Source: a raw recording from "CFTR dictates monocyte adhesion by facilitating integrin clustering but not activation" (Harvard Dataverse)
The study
The authors ask what role the chloride channel CFTR, mutated in cystic fibrosis, plays in monocyte adhesion and in the integrins that support it. The flow-chamber recordings cover three experiment days, with or without the chemokine CCL2 and with 0, 10 or 50 µM CFTR inhibitor, to compare cell behaviour under flow.

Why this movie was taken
It is one of several fields with CCL2 and no inhibitor. 'Rolling' in the file name is the assay, not a description of each cell. The sheets label the run '5P10I10CCL2'; the paper describes a chamber coated with P-selectin and ICAM-1. The monocytes' source is not recorded for this assay (human blood elsewhere in the study). Greyscale is transmitted light with DIC-like relief; integrins are not labelled. The dark band at the top appears to be the channel wall. Flow runs right to left (inferred). The field is 512 x 512 px, about 0.97 µm per pixel (inferred). Every third raw frame is shown: 200 frames, 0.3 s apart, 0 to 59.7 s, without registration. Nothing is recorded as added during filming. Shear stress and time since flow began are unknown; cell density differs between fields.

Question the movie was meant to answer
How do monocytes behave at the coated surface under flow with CCL2 and no CFTR inhibitor?

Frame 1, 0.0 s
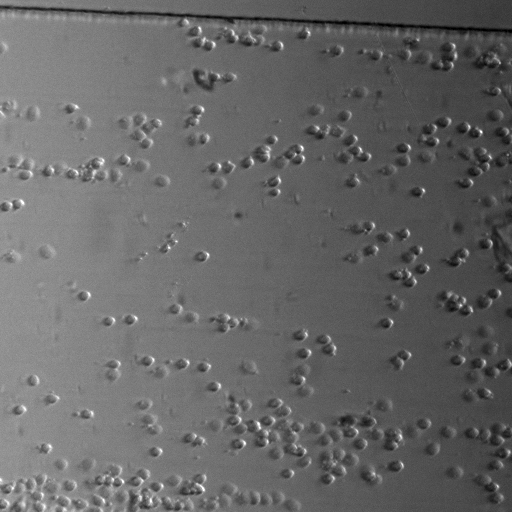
Monocytes are settled on or near a chamber surface that imitates inflamed vessel wall, reduced to P-selectin, ICAM-1 and the chemokine CCL2. In vessels, PSGL-1 on the monocyte's microvilli forms fast, short-lived bonds with P-selectin, so flow rolls the cell along as bonds break at the rear and form at the front. CCL2 then signals through CCR2 to switch β2 integrins such as LFA-1 into a high-affinity form that grips ICAM-1 and can stop the cell. The study asks whether CFTR affects this step; with no inhibitor here, this field is a reference for how CCL2-exposed cells behave.

Many monocytes are already present, singly, in small groups and in a dense band far from the channel wall. Most are compact and round, about 10 µm across, with little sign of the flattening that follows firm adhesion and spreading. Some carry small knobs or attached particles, possibly membrane protrusions, platelets or debris. Crisp cells probably lie at the coated surface, while blurred ones sit at another depth. Groups may form when held cells catch passing ones, though uneven coating or settling could also produce them. One frame cannot separate arrested cells from rolling ones; displacement along the flow will.

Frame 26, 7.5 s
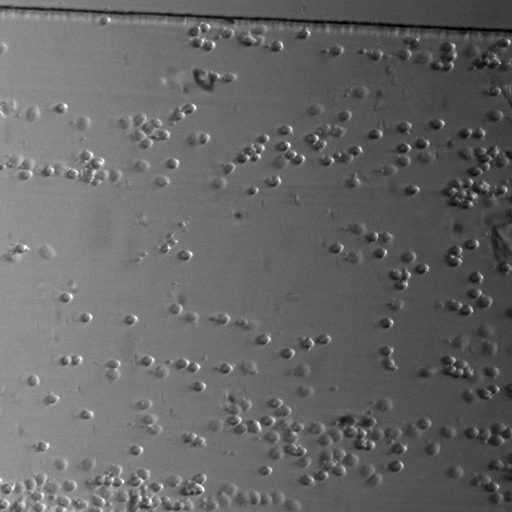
The monocytes now separate into slow movers and held cells, and the held ones are the large majority. About four in five of the cells that can be followed stay put, including nearly all of the dense band, while some 40 crisp, round cells creep downstream, mostly at 1–4 µm/s, one-half diameter or less per second. Such slow travel fits rolling on P-selectin, with bonds breaking and re-forming through PSGL-1, although rotation cannot be resolved. Held cells, many equally round, may have engaged β2 integrin with ICAM-1 after the CCL2 signal, but 7.5 s of immobility could also be a long pause.

Most pale, blurred cells do not move. Crisp cells catch against some, skirt them and continue, so the earlier reading of another depth now looks less likely: many are probably firmly attached, flattened cells on the same surface. Held cells thus act as obstacles and brief capture sites. A knobby cluster on the upstream side breaks up within about a second, and by 7.5 s a large aggregate has arrived on that side, probably carried in by flow, since growth or crawling could not assemble it so fast.

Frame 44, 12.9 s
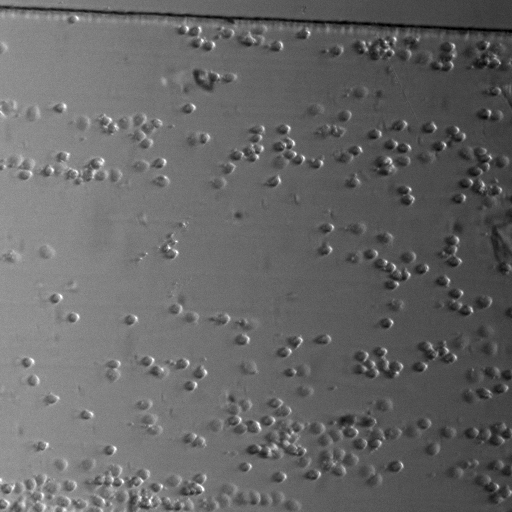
Flow is now delivering monocytes in loose aggregates, and cells already on the surface capture them. One aggregate of roughly eight cells, held back upstream until 7.5 s, jumps about 30 µm between 7.8 and 8.1 s, at 100 µm/s or more and some thirtyfold faster than single rollers. Its two leading cells reach a nearly stationary pair and the whole aggregate brakes within a fraction of a second; from about 9 s it strings out behind the pair, then creeps and loosens. A second group brakes just upstream after 10.2 s. A cluster probably gathers more drag per surface bond because few of its cells touch P-selectin; once stalled, more cells reach the coating and roll individually. In other leukocytes, L-selectin–PSGL-1 bonds between cells assist such secondary capture, but simple obstruction would look similar here.

Capture is often temporary: another aggregate crosses the held cells of the dense band, spreading out as it slows. The large upstream aggregate is gone by 9.3 s, which supports its arrival by flow. Meanwhile single rollers keep creeping at 2–6 µm/s, and many isolated cells have not shifted, strengthening the case for their arrest.

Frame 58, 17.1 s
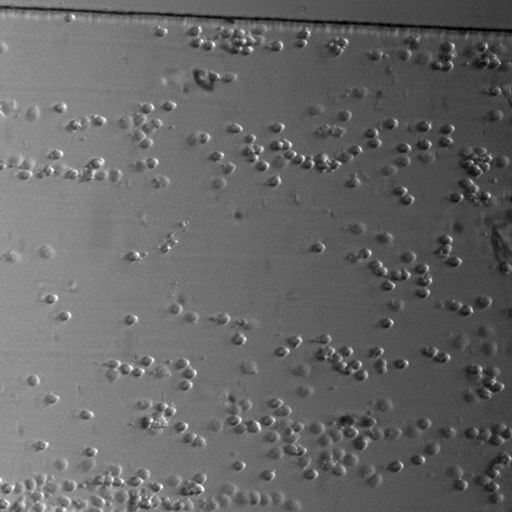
Capture of aggregates now looks like a stop-and-go process. One cluster stalls among the held cells of the dense downstream group until about 15.6 s, breaks loose, travels roughly 70 µm within a second, then almost stops against pale, attached cells. The release probably comes when drag ruptures a few shared bonds at once, and the next held cells give it new contacts. Near the wall, another cluster moves at about 33 µm/s until it packs against stationary cells. A third joins held cells on the upstream side, making a tight rosette by 17.1 s.

A further aggregate crosses the field uncaptured at about 250 µm/s or more and is gone by 16.5 s, so the 40 µm/s clusters were probably already braked by surface contact.

Single monocytes also differ: many still creep at 2–4 µm/s, yet one roller blurs at 15.0 s and vanishes by 15.6 s, probably detaching, while its neighbour keeps rolling. Several isolated round cells remain fixed.

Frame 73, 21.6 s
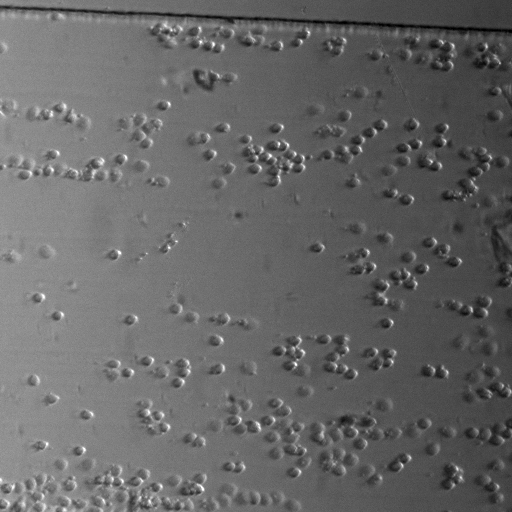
Held monocytes act less as permanent anchors than as places where clusters pause, rearrange and shed cells. The rosette that tightened upstream opens into a loose string, and several of its cells move on until a pair stands beside a pale attached cell. Near the wall, the packed cluster releases cells after about 20 s; they travel at roughly 25–35 µm/s toward the next held cell. In mid-field a curved chain breaks, and its downstream part gathers on slower cells. Probably the load shifts among a few P-selectin bonds until they fail together, while cells that keep surface contact stay behind.

A small knobby cluster enters at about 40 µm/s and slows to near 10 µm/s as it meets and skirts another pale cell, so attached monocytes again brake passing ones.

Single monocytes still roll at 1–5 µm/s. One rolls clear of small particles that have been stuck to the surface since the recording began, before the cell reached them. They are therefore platelets, fragments or debris on the coating rather than its protrusions. Several isolated round cells have not shifted since the start, consistent with integrin-mediated arrest without obvious spreading.

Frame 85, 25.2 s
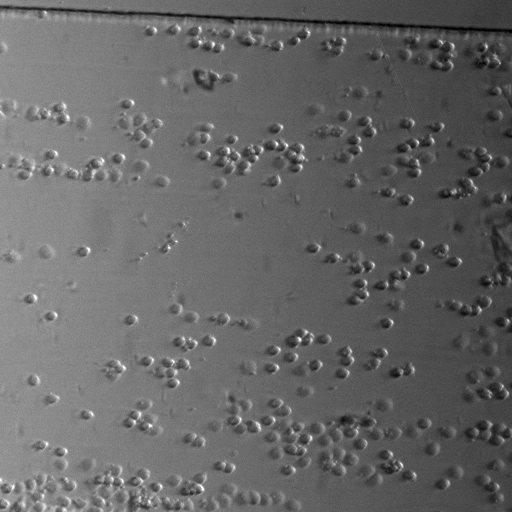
Most capture is still brief, and as monocytes roll off they expose the attached cells that slowed them. In mid-field a roller works past a pale cell and continues at roughly 10 µm/s, leaving it in place. On the upstream side, the remaining pair of the former rosette moves on by about 15–20 µm, and a pale cell appears where it had rested. This supports the view that pale cells are anchors outlasting their cargo. Because crisp cells overlap them, some rollers may pass over flattened neighbours rather than only around them.

The large mid-field group stretches downstream into a string as its cells advance at different speeds, probably because each holds a different number of P-selectin bonds. Below it, a small knot breaks away between 24.0 and 24.6 s. A pair then stands some 70–90 µm farther downstream beside a slow roller, probably the same cells recaptured.

Single rollers travel at about 1–10 µm/s. Yet they are outnumbered: roughly seven in ten of the monocytes that can be followed are holding still, many of them fixed and round, so the arrested population persists.

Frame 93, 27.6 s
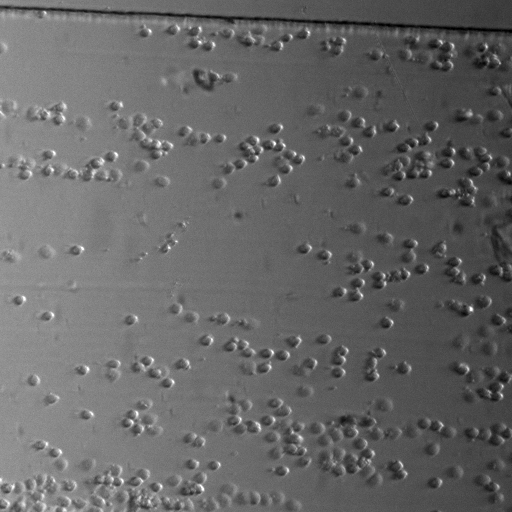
Flow keeps delivering monocytes faster than the held ones can retain them, so aggregates are divided among several brief capture sites. A new aggregate enters on the upstream side around 26.1 s and advances at roughly 50–60 µm/s. It leaves some cells behind near the knobby cluster, while the rest reach pale attached cells farther downstream by 27.6 s. Just below, cells leave a packed group at about 25–30 µm/s, and several stop against an isolated round cell that has not shifted. This unspread cell can therefore brake others too, though bonding and simple obstruction still look alike.

Release can be abrupt: the large mid-field string stays together until about 27.3 s, then several cells have apparently jumped some 70 µm to the next attached group by 27.6 s. This fits sudden failure of shared P-selectin bonds. Single rollers continue at 2–8 µm/s, while isolated neighbours remain fixed, so the difference probably lies in each cell's bonds, including integrin engagement, rather than in local flow alone.

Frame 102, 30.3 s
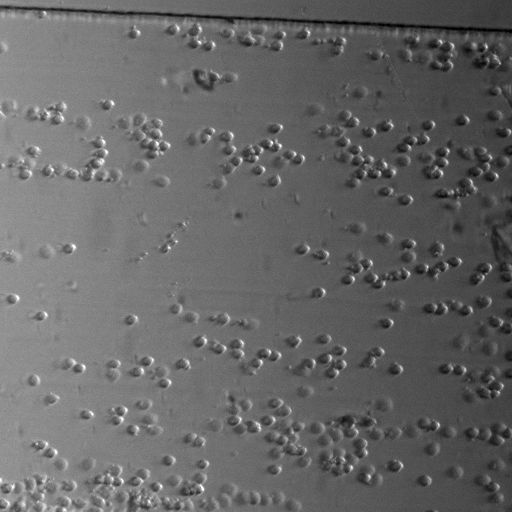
Monocytes at the surface keep passing aggregates from one attached cell to the next, and the central upstream mass shows the full cycle. It draws together and creeps at about 4–7 µm/s until 29.4 s, then surges at roughly 30–35 µm/s before spreading against pale cells about 45 µm downstream. Pale cells become clearer where it rested, again suggesting anchors that outlast their cargo. The slow phase probably reflects several bonds sharing the drag, and the surge their failure nearly together.

A second, knobby cluster unpacks into a row instead, its leading cell pulling ahead at about 20–30 µm/s by 30.3 s. This fits uneven bond numbers among its cells, with cell–cell contacts paying out rather than snapping.

Of two adjacent rollers in mid-field, one is lost between 28.8 and 29.4 s, probably by detachment. Other single cells roll at 2–4 µm/s while several isolated round ones stay fixed, so CCL2 exposure still coexists with both rolling and arrest.

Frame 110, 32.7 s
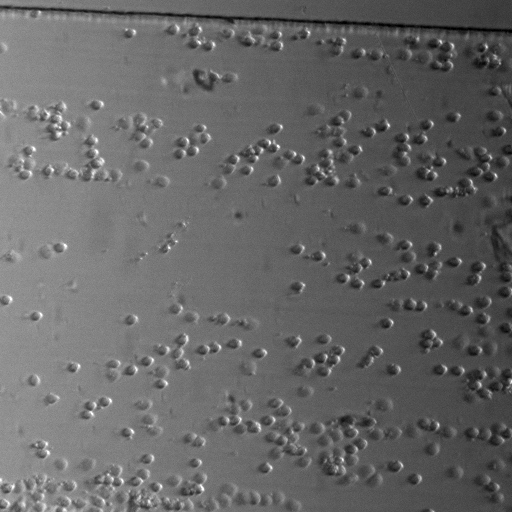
Release and recapture now run in sequence within one aggregate. On the downstream side, a mass of monocytes resting on pale attached cells pays out into a chain from about 30.6 to 31.8 s, then most of it lets go and is packed against the next held group by 32.4 s, roughly 90 µm from its start. The pale cells stay behind. Cell–cell contacts probably shared the load until the rear bonds failed.

Farther upstream, the central mass surges again at roughly 60 µm/s around 31.2–31.5 s, then brakes to about 10 µm/s. A new cluster enters at a similar speed, apparently leaves a cell near pale neighbours and draws into a four-cell rosette creeping at about 10 µm/s. No pale cell is evident beneath the rosette, so its own P-selectin bonds may contribute to braking.

One single roller speeds up from about 3 to 16 µm/s, so bond number probably fluctuates within a cell too. Others keep near 3–4 µm/s, while isolated round cells remain fixed.

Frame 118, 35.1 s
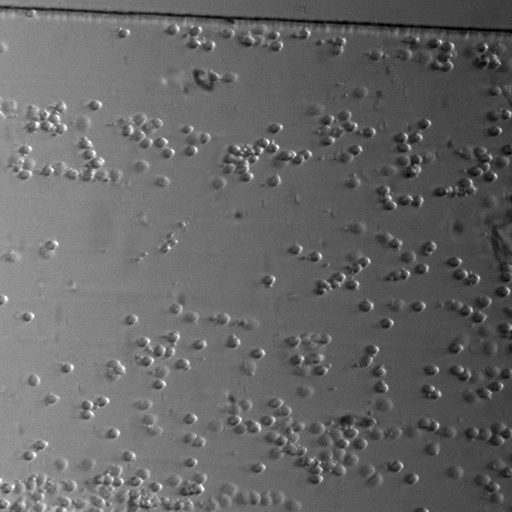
Stored load is now being released in rapid surges, and each one ends where monocytes find new contacts. The mid-field mass lets go around 33.0 s, crosses about 45–50 µm with a peak near 90 µm/s, and comes to rest against the next held group by 33.6 s. The four-cell rosette covers roughly 25 µm, nearly pauses at 33.6–33.9 s, then surges at about 70 µm/s and opens into a row bridging two downstream groups. By 35.1 s these cells blur, so the new contacts are already yielding.

A single monocyte shows the same stop-and-go: it breaks from a pale cell after 33.6 s, travels some 30 µm within 0.6 s, then creeps at about 7 µm/s where no attached cell is evident. It probably re-formed P-selectin bonds directly with the coating, so braking need not require a neighbour. The pale cell stays.

Other rollers move at 2–12 µm/s, while many round cells have kept their place for 35 s, strengthening the case for arrest.

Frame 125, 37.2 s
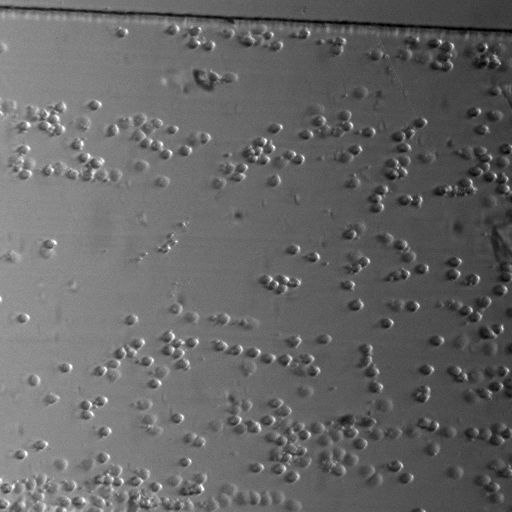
A rolling monocyte can itself serve as a capture site. The mid-field chain lets go after 35.7 s, surges at roughly 100 µm/s and is braked by about 36.0–36.6 s behind a single cell that had been creeping at 1–2 µm/s. No pale attached cell is evident there, and the roller barely shifts under its new load. The arrivals are therefore probably sharing drag through their own P-selectin bonds, although cell–cell bonding or simple obstruction could also help.

Farther downstream, the new contacts of the blurring row do fail. Its cells surge at about 100 µm/s between 35.4 and 35.7 s, then string out as a nearly regular chain about 90 µm long, while two of the cells beside which they had paused stay behind. This chain creeps rather than surging, perhaps because more of its cells now touch the coating.

Another monocyte leaves a pale cell and slows against the next one, roughly 27 µm on. Single rollers travel at 2–12 µm/s, and several isolated cells remain fixed.

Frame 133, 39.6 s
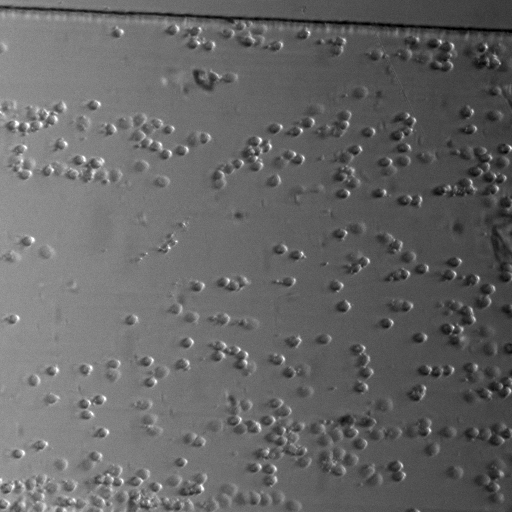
Loads caught a moment ago are now breaking free, showing that capture by a rolling monocyte is brief too. The mid-field cluster stays packed until about 37.5 s, then travels roughly 45 µm by 38.4 s, leaving its rear cell creeping at about 2 µm/s. The cluster stalls for about a second with no pale cell evident beneath it, while one member pulls 30 µm ahead and also stops. Re-formed P-selectin bonds with the coating probably account for both halts.

The downstream groups ahead of the regular chain empty faster: many cells blur and leave between about 38.1 and 38.7 s, and the chain breaks up. Pale cells and a few round ones remain, so the tightest-held monocytes, perhaps integrin-anchored, are sorted from the passengers.

Farther downstream, one roller seems to be passing into a firmer hold. It had travelled about 45 µm at some 3 µm/s since 24 s, and after about 38 s it slows below 1 µm/s on a stretch of coating with no attached neighbour ahead. Integrin engagement would explain this, although a long selectin-borne pause is still possible. Other single rollers keep to 4–9 µm/s, while many isolated cells remain fixed.

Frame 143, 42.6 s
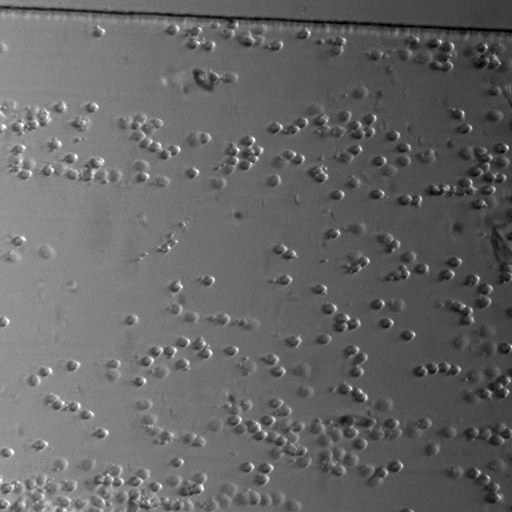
Monocytes loading a slow roller from behind can dislodge the whole group, so a rolling cell is only a weak brake. The mid-field trio lets go after 39.6 s and by 40.2 s packs against the member that had pulled about 30 µm ahead. The pack holds until about 40.5 s, then shifts downstream, and most of it is gone by 42.6 s. The trailing cell has separated and creeps at roughly 2 µm/s, probably on its own P-selectin bonds; another cell remains downstream, but its identity is uncertain.

Just below, a group surges between 41.1 and 41.7 s and opens into a row reaching downstream cells. It leaves one monocyte behind and uncovers a pale anchor. Upstream, a knot crosses about 55 µm by 40.2 s before stalling against a slow string. Another cluster jumps some 60 µm within 0.3 s, stops at 41.7 s against a fixed round cell, and slips on to a single roller by 42.6 s.

Single rollers mostly keep to 2–6 µm/s. The roller that slowed at 38 s has moved barely a micrometre since, and roughly seven in ten of the trackable monocytes are holding still, so arrest withstands this traffic.

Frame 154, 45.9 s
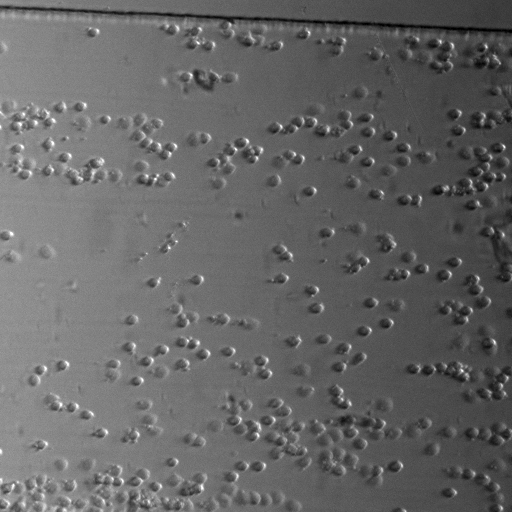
Single rollers are now coming to rest on the coating, the step from rolling to arrest that CCL2 is expected to favour. One upstream cell that had rolled at about 2–3 µm/s slides past a pale neighbour and stops near 45.6 s with nothing ahead of it. Another, far downstream, had already paused for about 8 s, moves on by some 12 µm after 42 s and halts again by 45.3 s. That second history is a warning that a halt of a few seconds is not yet arrest. The earlier arrested roller still holds.

Rolling monocytes can also hold an incoming load. Upstream, a knobby cluster arrives among pale attached cells around 43.8 s, travels at about 30–40 µm/s, then meets a creeping four-cell chain and slows to roughly 10 µm/s. The chain's leading cell barely advances after contact, so several chain members probably share the drag through their own P-selectin bonds.

Elsewhere, a mid-field trio leaves its site by 43.2 s and was probably caught some 115 µm on, where several cells appear along a line of attached ones; most have left again by 45.0 s. A knobby group nearer the wall travels about 125 µm by 43.8 s.

One monocyte jumps about 30 µm past a fixed neighbour by 43.8 s, then nearly stops with no pale cell evident, fitting rebinding to the coating. Other rollers keep to about 3–8 µm/s.

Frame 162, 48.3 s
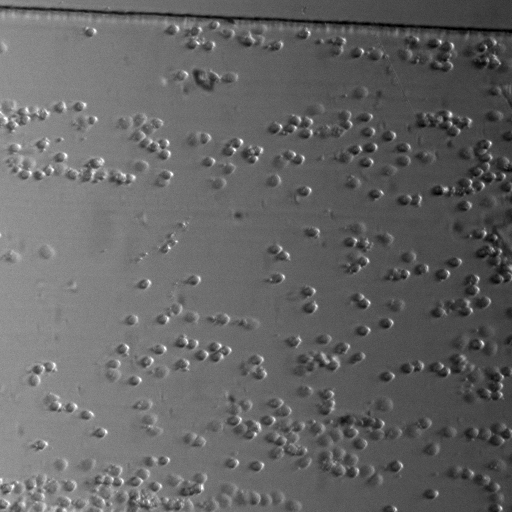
Cells that seemed to hold an incoming load are now being overridden by it, so the chain I credited with retaining newcomers kept them only briefly. Upstream, the knobby cluster bunches up alongside the creeping chain by 46.8–47.1 s, and the chain's leading cell is driven forward about 20 µm in a little over a second. The outer cells blur at 47.4 s, and by 48.0 s a packed group has crossed about 65 µm, at 100 µm/s or more, to stop among rollers and a pale attached cell. About five monocytes stay behind as a string, whose front slows to only about 3 µm/s once the load has gone. This is direct support for load-dependent rolling: added drag speeds the bonded cell, and losing it restores slow rolling, while drag breaks the weaker contacts of passengers stacked beside or above.

Near the upstream edge, another packed row surges at about 80 µm/s between 48.0 and 48.3 s and exposes a pale anchor. A knobby cell leaves a second anchor, then nearly stalls about 15 µm on, probably on fresh bonds. Single rollers keep to 2–7 µm/s. The two that stopped by 45.6 s have not moved on, and many isolated round cells remain fixed.

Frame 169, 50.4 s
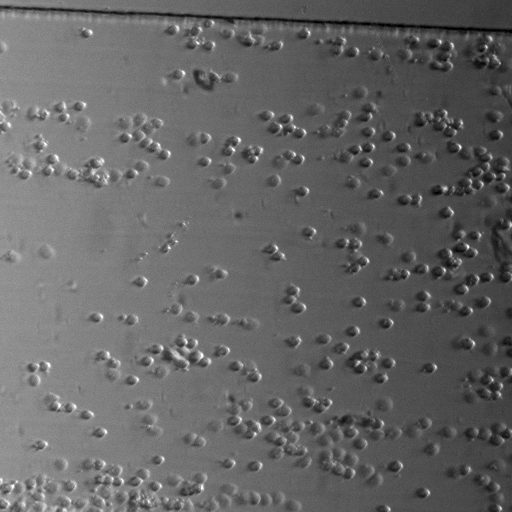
Packed monocytes are repeating the catch-and-release cycle, and contact with slow rollers again marks where they stop. The mid-field knot, probably the group that had just arrived by 48.0 s, lets go by 48.6 s and by 49.2 s jams into a row some 100 µm or more downstream. It leaves behind a pale anchor and one creeping cell. Several row members barely shift, but some packed cells blur again by 50.4 s, so this capture may also be failing.

Farther upstream, a chain draws into a rosette that holds until 49.2 s, crosses about 70 µm by 49.8 s, then creeps at roughly 10 µm/s after meeting a single slow roller. No pale cell is evident there, so new P-selectin bonds probably share the load with that roller. One rosette member stays behind, rolling at about 3 µm/s, probably because its own bonds survived.

Single rollers keep to about 2–4 µm/s, while several isolated round cells remain fixed beside this traffic.

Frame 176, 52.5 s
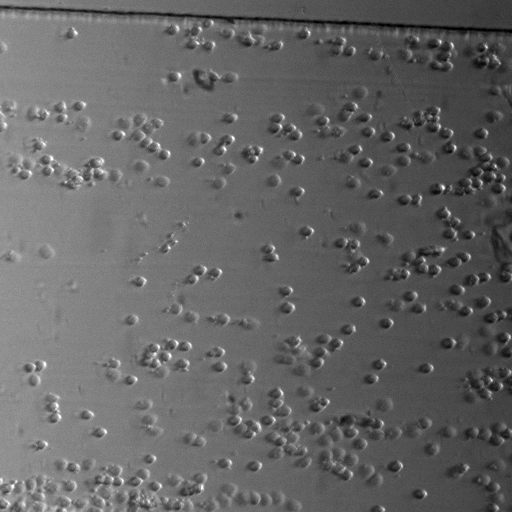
Monocyte clusters that fail at one site now meet different fates, depending on whether they find new contacts. The mid-field row does yield: a tight knot leaves after 50.4 s, covers about 60 µm by 51.0 s and is gone by 51.6 s, with no matching group held downstream, so it probably left the field uncaptured. Several cells stay behind as a loose ring, presumably those with their own P-selectin bonds.

The rosette upstream of it lets go after 50.7 s at roughly 60 µm/s. It slows to about 15–20 µm/s among slow rollers and opens out until its leading cells blur again at 52.5 s, so this braking looks partial. Two neighbours stay behind, creeping at about 4 µm/s.

Near the upstream edge, one monocyte jumps about 35 µm between 51.6 and 51.9 s, then almost stops between two slow cells, so secondary capture also works on single cells, by bonding or obstruction. Other rollers keep to 2–7 µm/s; several isolated cells remain fixed and round.

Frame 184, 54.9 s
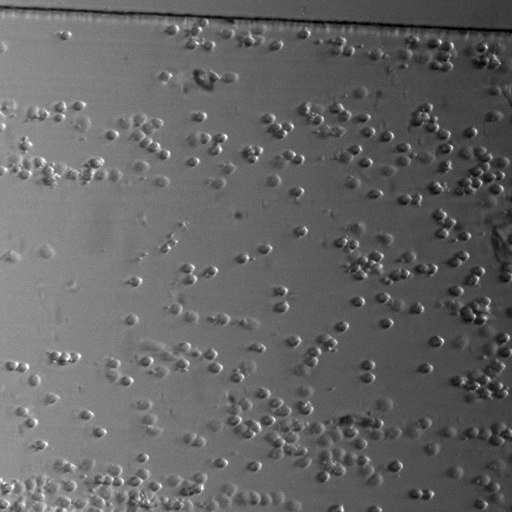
Monocytes left behind after a surge do not necessarily have secure bonds: the loose ring I credited with surviving P-selectin contacts now gives way. It tightens, and by 54.9 s four of its cells, probably, roll as a row about 90 µm downstream, still at 30–40 µm/s. The following group reaches cells near the vacated site, gathers into a rosette by 54.6 s, then partly blurs away at 54.9 s while several neighbours stay.

Farther upstream, a cluster pauses at a pale attached cell until about 53.4 s, passes it, and packs against held monocytes roughly 30 µm on. The exposed pale cell again looks like an anchor. Near the upstream edge, arriving cells pile into a new rosette between 54.0 and 54.9 s.

A mid-field pair splits by 53.7 s: one cell jumps about 20–25 µm, then creeps at about 4 µm/s with no pale cell evident, probably on new coating bonds, while its partner barely moves. Other rollers mostly keep to 1–5 µm/s, and isolated round cells remain fixed.

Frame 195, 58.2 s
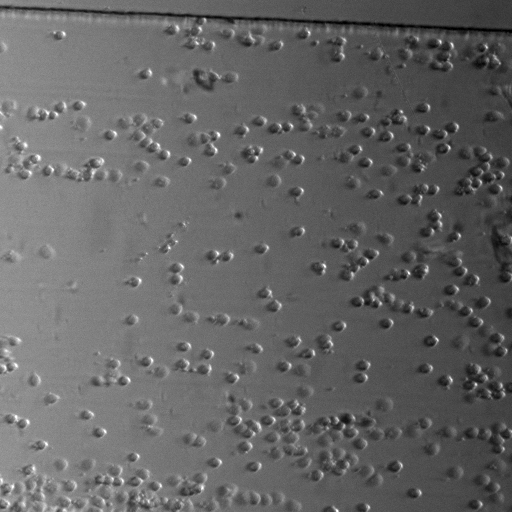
Monocytes are still being handed from one brief hold to the next as the recording nears its end. The new rosette near the upstream edge packs until about 56.1 s, lets go and covers some 90 µm by 57.6 s. It then stops behind two slow rollers that had just come together. Several of its cells are left strung out behind it, probably on their own P-selectin bonds.

Downstream, the cells blurring away at 54.9 s are recaptured about 40 µm on. They hold until about 57.0 s, then leave as a row at roughly 80–90 µm/s. The earlier four-cell row is lost from its site by 55.5 s, so its slower rolling was not a lasting capture.

In mid-field, a couple of cells leave a cluster by 57.6 s, jump about 25–30 µm and nearly stall with no pale cell evident, again fitting new coating bonds. Single rollers mostly keep to 1–6 µm/s. Several isolated round cells have now stayed fixed for nearly a minute, so arrest, probably integrin-mediated, persists without obvious spreading.

